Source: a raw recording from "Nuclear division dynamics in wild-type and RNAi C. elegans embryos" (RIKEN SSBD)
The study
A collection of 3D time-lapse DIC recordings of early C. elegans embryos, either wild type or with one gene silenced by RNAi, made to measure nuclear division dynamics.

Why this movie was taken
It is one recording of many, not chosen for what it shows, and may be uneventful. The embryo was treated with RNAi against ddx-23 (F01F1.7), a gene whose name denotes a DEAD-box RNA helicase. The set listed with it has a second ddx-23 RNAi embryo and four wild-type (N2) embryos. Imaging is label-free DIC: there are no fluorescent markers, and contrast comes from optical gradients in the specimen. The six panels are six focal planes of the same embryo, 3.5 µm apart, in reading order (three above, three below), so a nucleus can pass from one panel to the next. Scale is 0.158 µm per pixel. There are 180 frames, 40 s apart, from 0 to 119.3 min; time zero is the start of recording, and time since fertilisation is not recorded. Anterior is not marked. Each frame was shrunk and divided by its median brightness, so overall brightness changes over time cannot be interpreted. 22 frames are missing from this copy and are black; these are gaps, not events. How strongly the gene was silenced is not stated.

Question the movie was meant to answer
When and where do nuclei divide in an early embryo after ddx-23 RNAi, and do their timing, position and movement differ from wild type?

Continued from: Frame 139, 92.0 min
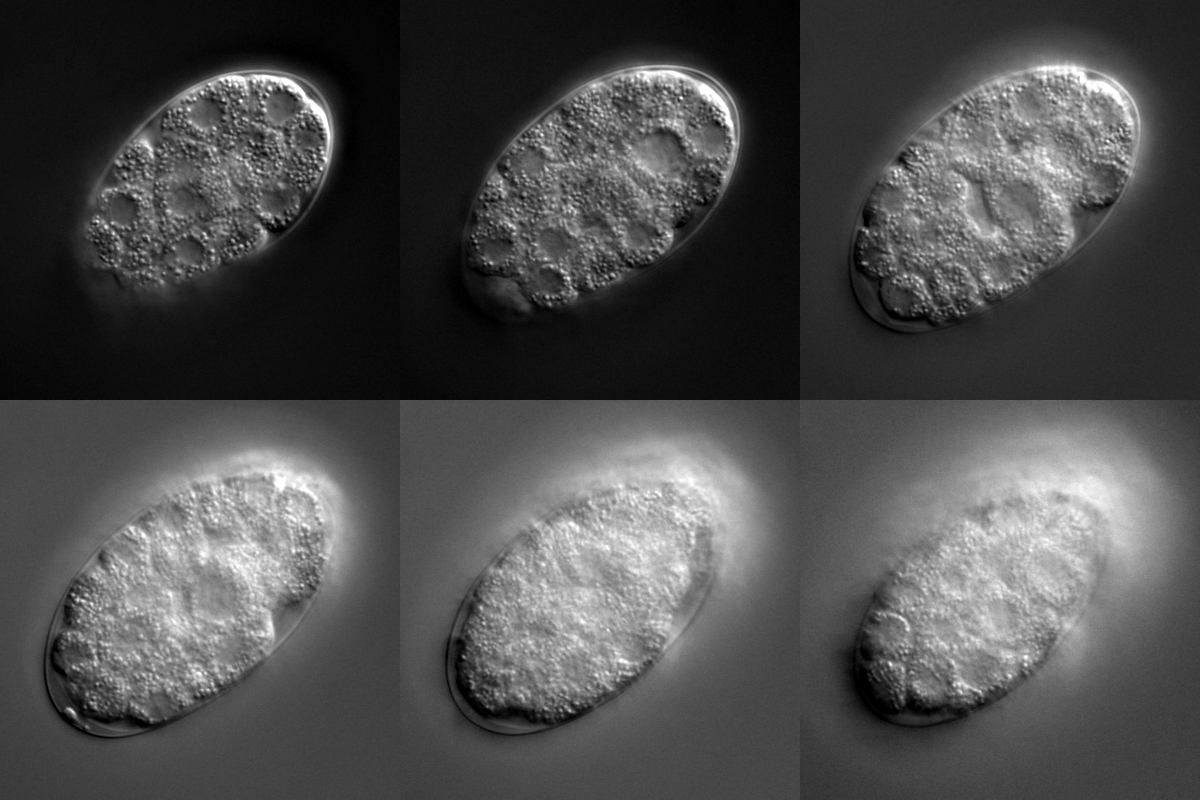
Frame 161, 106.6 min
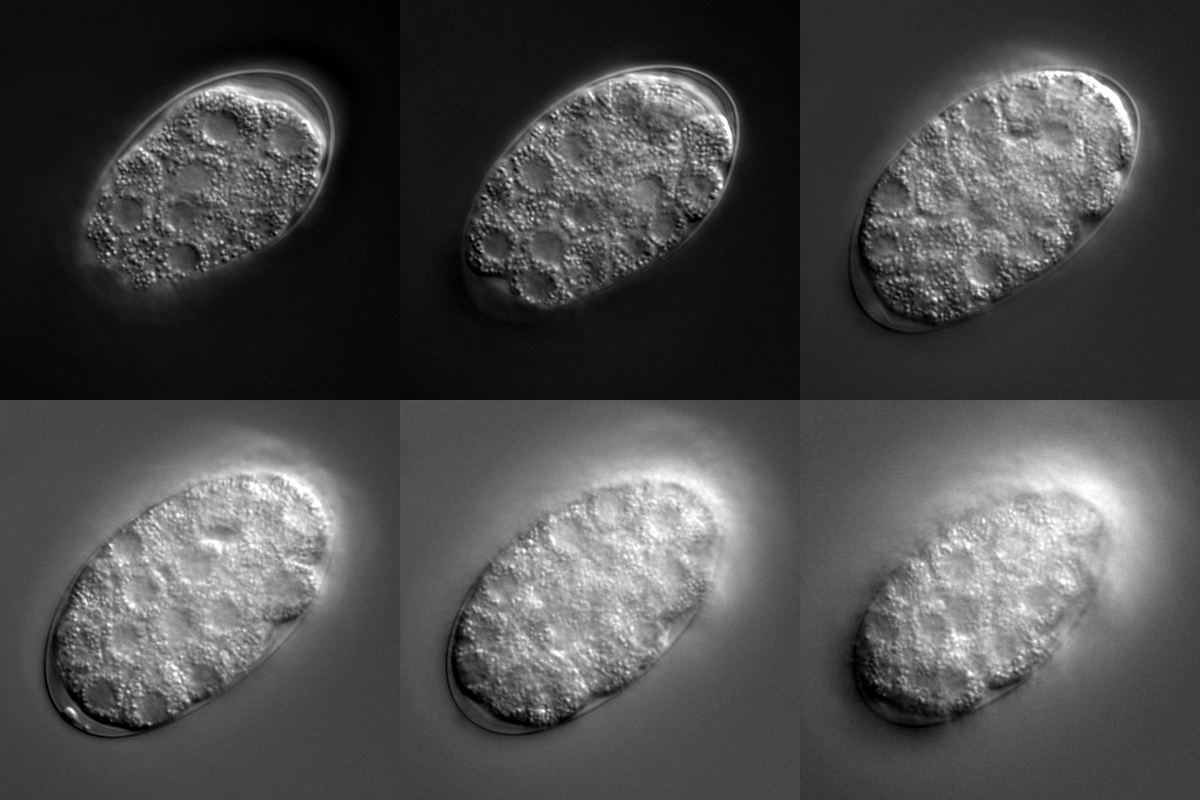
The probable E daughters have now entered mitosis, about 40 min after E did, ending their long gap phase; the wild-type figure is 42 min (PMC4152275). The more posterior nucleus is gone by 94.6 min; the one beside the internal cleft is a broad, oblong clearing then and a mottled zone by 96.6 min, probably a spindle. Smaller nuclei lie nearby by 104–106.6 min, suggesting four E descendants, though I cannot trace each one.

Gastrulation is closing over them, but late. The ventral notch stays deep between two rounded neighbours until about 100 min and becomes shallow only by 106.6 min, while the internal cleft narrows and largely disappears. In wild type, apical actomyosin pulls the E daughters inward, and an E cell still partly exposed when it divides counts as a gastrulation defect (PMC10081768). Here the notch is still open as they enter mitosis, so internalisation may be slightly delayed. I cannot resolve whether any E surface is exposed at its base, and a wild-type embryo of similar age also has a gap on its ventral side, so this is only a hint.

Most shallow AB nuclei stay crisp in interphase. The timing of the E division itself gives no clear sign of a ddx-23 defect.

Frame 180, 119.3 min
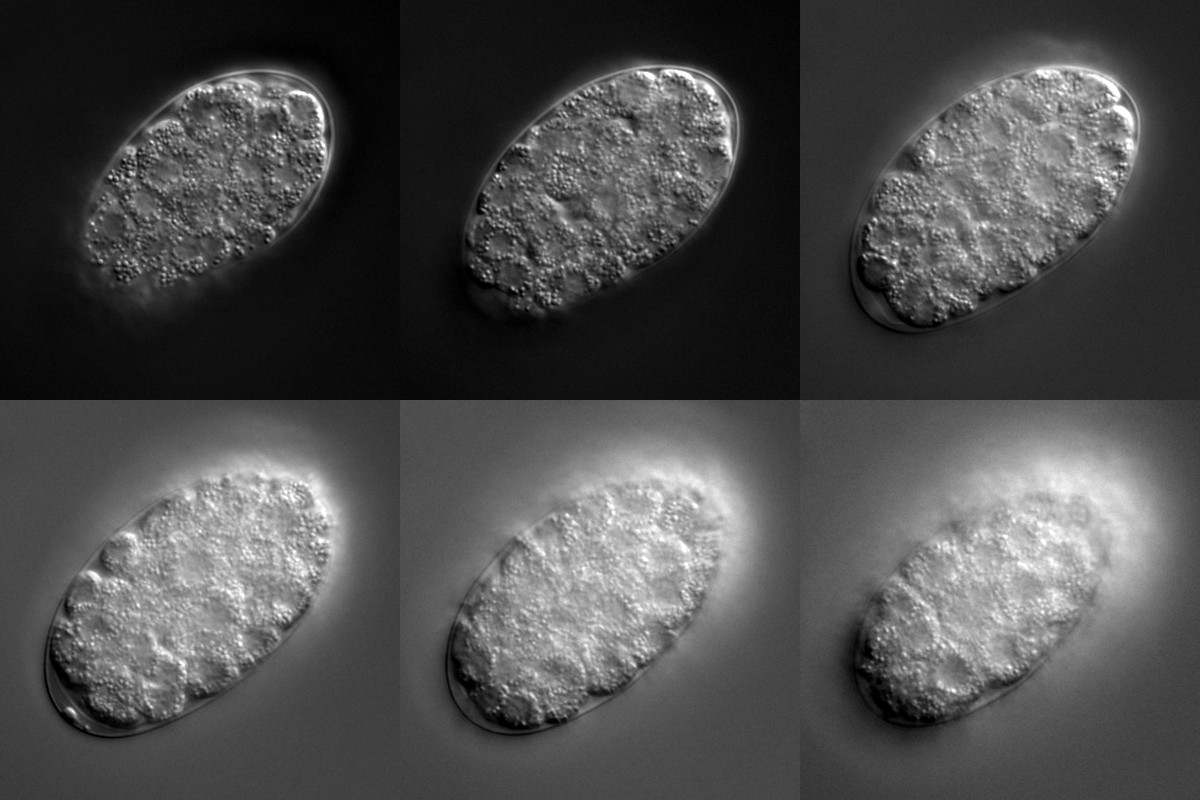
The AB descendants have entered another mitosis, spread over several minutes, and the C descendants divide alongside them as the recording ends. Several shallow AB nuclei soften from about 110 min and are lost by 113.3 min, while a dorsal-anterior one stays distinct until about 116 min. Envelope breakdown therefore comes about 24–27 min after the previous round, as in wild-type recordings. The large dorsal-posterior nuclei belong to C granddaughters: one fades and its cell cleaves at 112–113.3 min, and its sister stays crisp until 114.0 min and has divided by 116.0 min, 30 min or more after the previous C round.

From about 112 min cells round up, probably through cortical actomyosin tension. They bulge between dorsal and anterior clefts and push into the posterior shell space. By 119.3 min small nuclei are returning in some cells, but many lack clear outlines, so the round looks unfinished. Completion would give roughly 80–90 cells, though I cannot count them. The ventral surface stays without its former deep notch, consistent with gastrulation closure.

In other work, losing the E-lineage kinase WEE-1.1 shortens the E daughters' cycle (PMC4152275), and blocking zygotic transcription makes gastrulation fail (PMC4991786). The long gap and ventral closure here argue against severe early loss of gene expression, but weak silencing or a later ddx-23 defect remains possible.

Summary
Early *C. elegans* development divides a large cell without growth. Polarity, spindle positioning and lineage-specific cycle timing make the daughters unequal and asynchronous. This zygote began near prophase, broke down its envelope by 2.0 min and cleaved from 4.7 min into a larger AB and a smaller P1. AB divided around 18–19.3 min and P1 by 21.3 min, giving the four-cell diamond whose nuclei are clear at 26.7 min. ABa and ABp divided at 32–33 min, EMS around 37–38 min and P2 from 39.3 min, reaching eight cells by about 41 min.

Later AB mitoses began near 45, 62–63, 86–89 and 110–116 min, nearly synchronous at first and more spread by the last. MS and E divided at about 53–58 min, C at 58–60 min, P3 by 66 min, both C daughters at 82–83 min and C granddaughters at 112–116 min. Two probable E daughters moved inward by about 5–6 µm and waited until about 95 min to divide. The ventral notch closed after that, consistent with gastrulation. Many AB descendants were still finishing mitosis at 119.3 min.

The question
The movie answers much of this. Early division times and relative positions are well supported: first cleavage (4.7–7.3 min), AB before P1 (16–21.3 min), AB pair before EMS and P2 (30–40.7 min), and the 45–47 min AB round. Successive AB-lineage breakdowns were about 14–15, 14, 15, 17–18, 24 and 24–27 min apart. Two wild-type N2 embryos from the set gave about 14–15, 14–15, 15, 17, 24–25 and 24–27 min, so no AB-lineage delay is visible. After roughly 64 min, crowding, missing frames and coarse depth sampling make many individual lineages uncertain.

Order, size asymmetry and nuclear movement also look wild-type-like. Two embryos are few, and temperature and silencing strength are unknown, so a mild or later defect cannot be excluded.

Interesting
The probable E daughters waited about 40 min (roughly 55–95 min) while AB cells cycled around them, against 42 min in wild type (PMC4152275). In that work the long cycle depends on high WEE-1.1 in E, so early E gene expression probably survived RNAi. Both nuclei can be followed from about 67 min to their mitosis, so I am fairly sure of the interval, less so of the cause. A histone and end-3 reporter, plus ddx-23 knockdown measurement and intron-retention sequencing, would test it.

The ventral notch was still open when the E daughters entered mitosis and closed only by about 104–107 min. Wild-type E daughters should be fully covered before dividing (PMC10081768), so this may be a mild gastrulation delay, which weakened zygotic expression could cause. Confidence is low: the notch base is not resolved, and one N2 embryo has a ventral gap at a similar age. Membrane and myosin markers in ventrally mounted embryos would decide.

AB's furrow entered mainly from its free surface at 18.7–19.3 min. Both N2 embryos examined do the same, so this looks like normal geometry; contact with P1 may restrain the ring, but that cause is a guess. Imaging myosin in isolated AB cells, with or without a reattached P1, would separate contact from intrinsic off-centre closure.

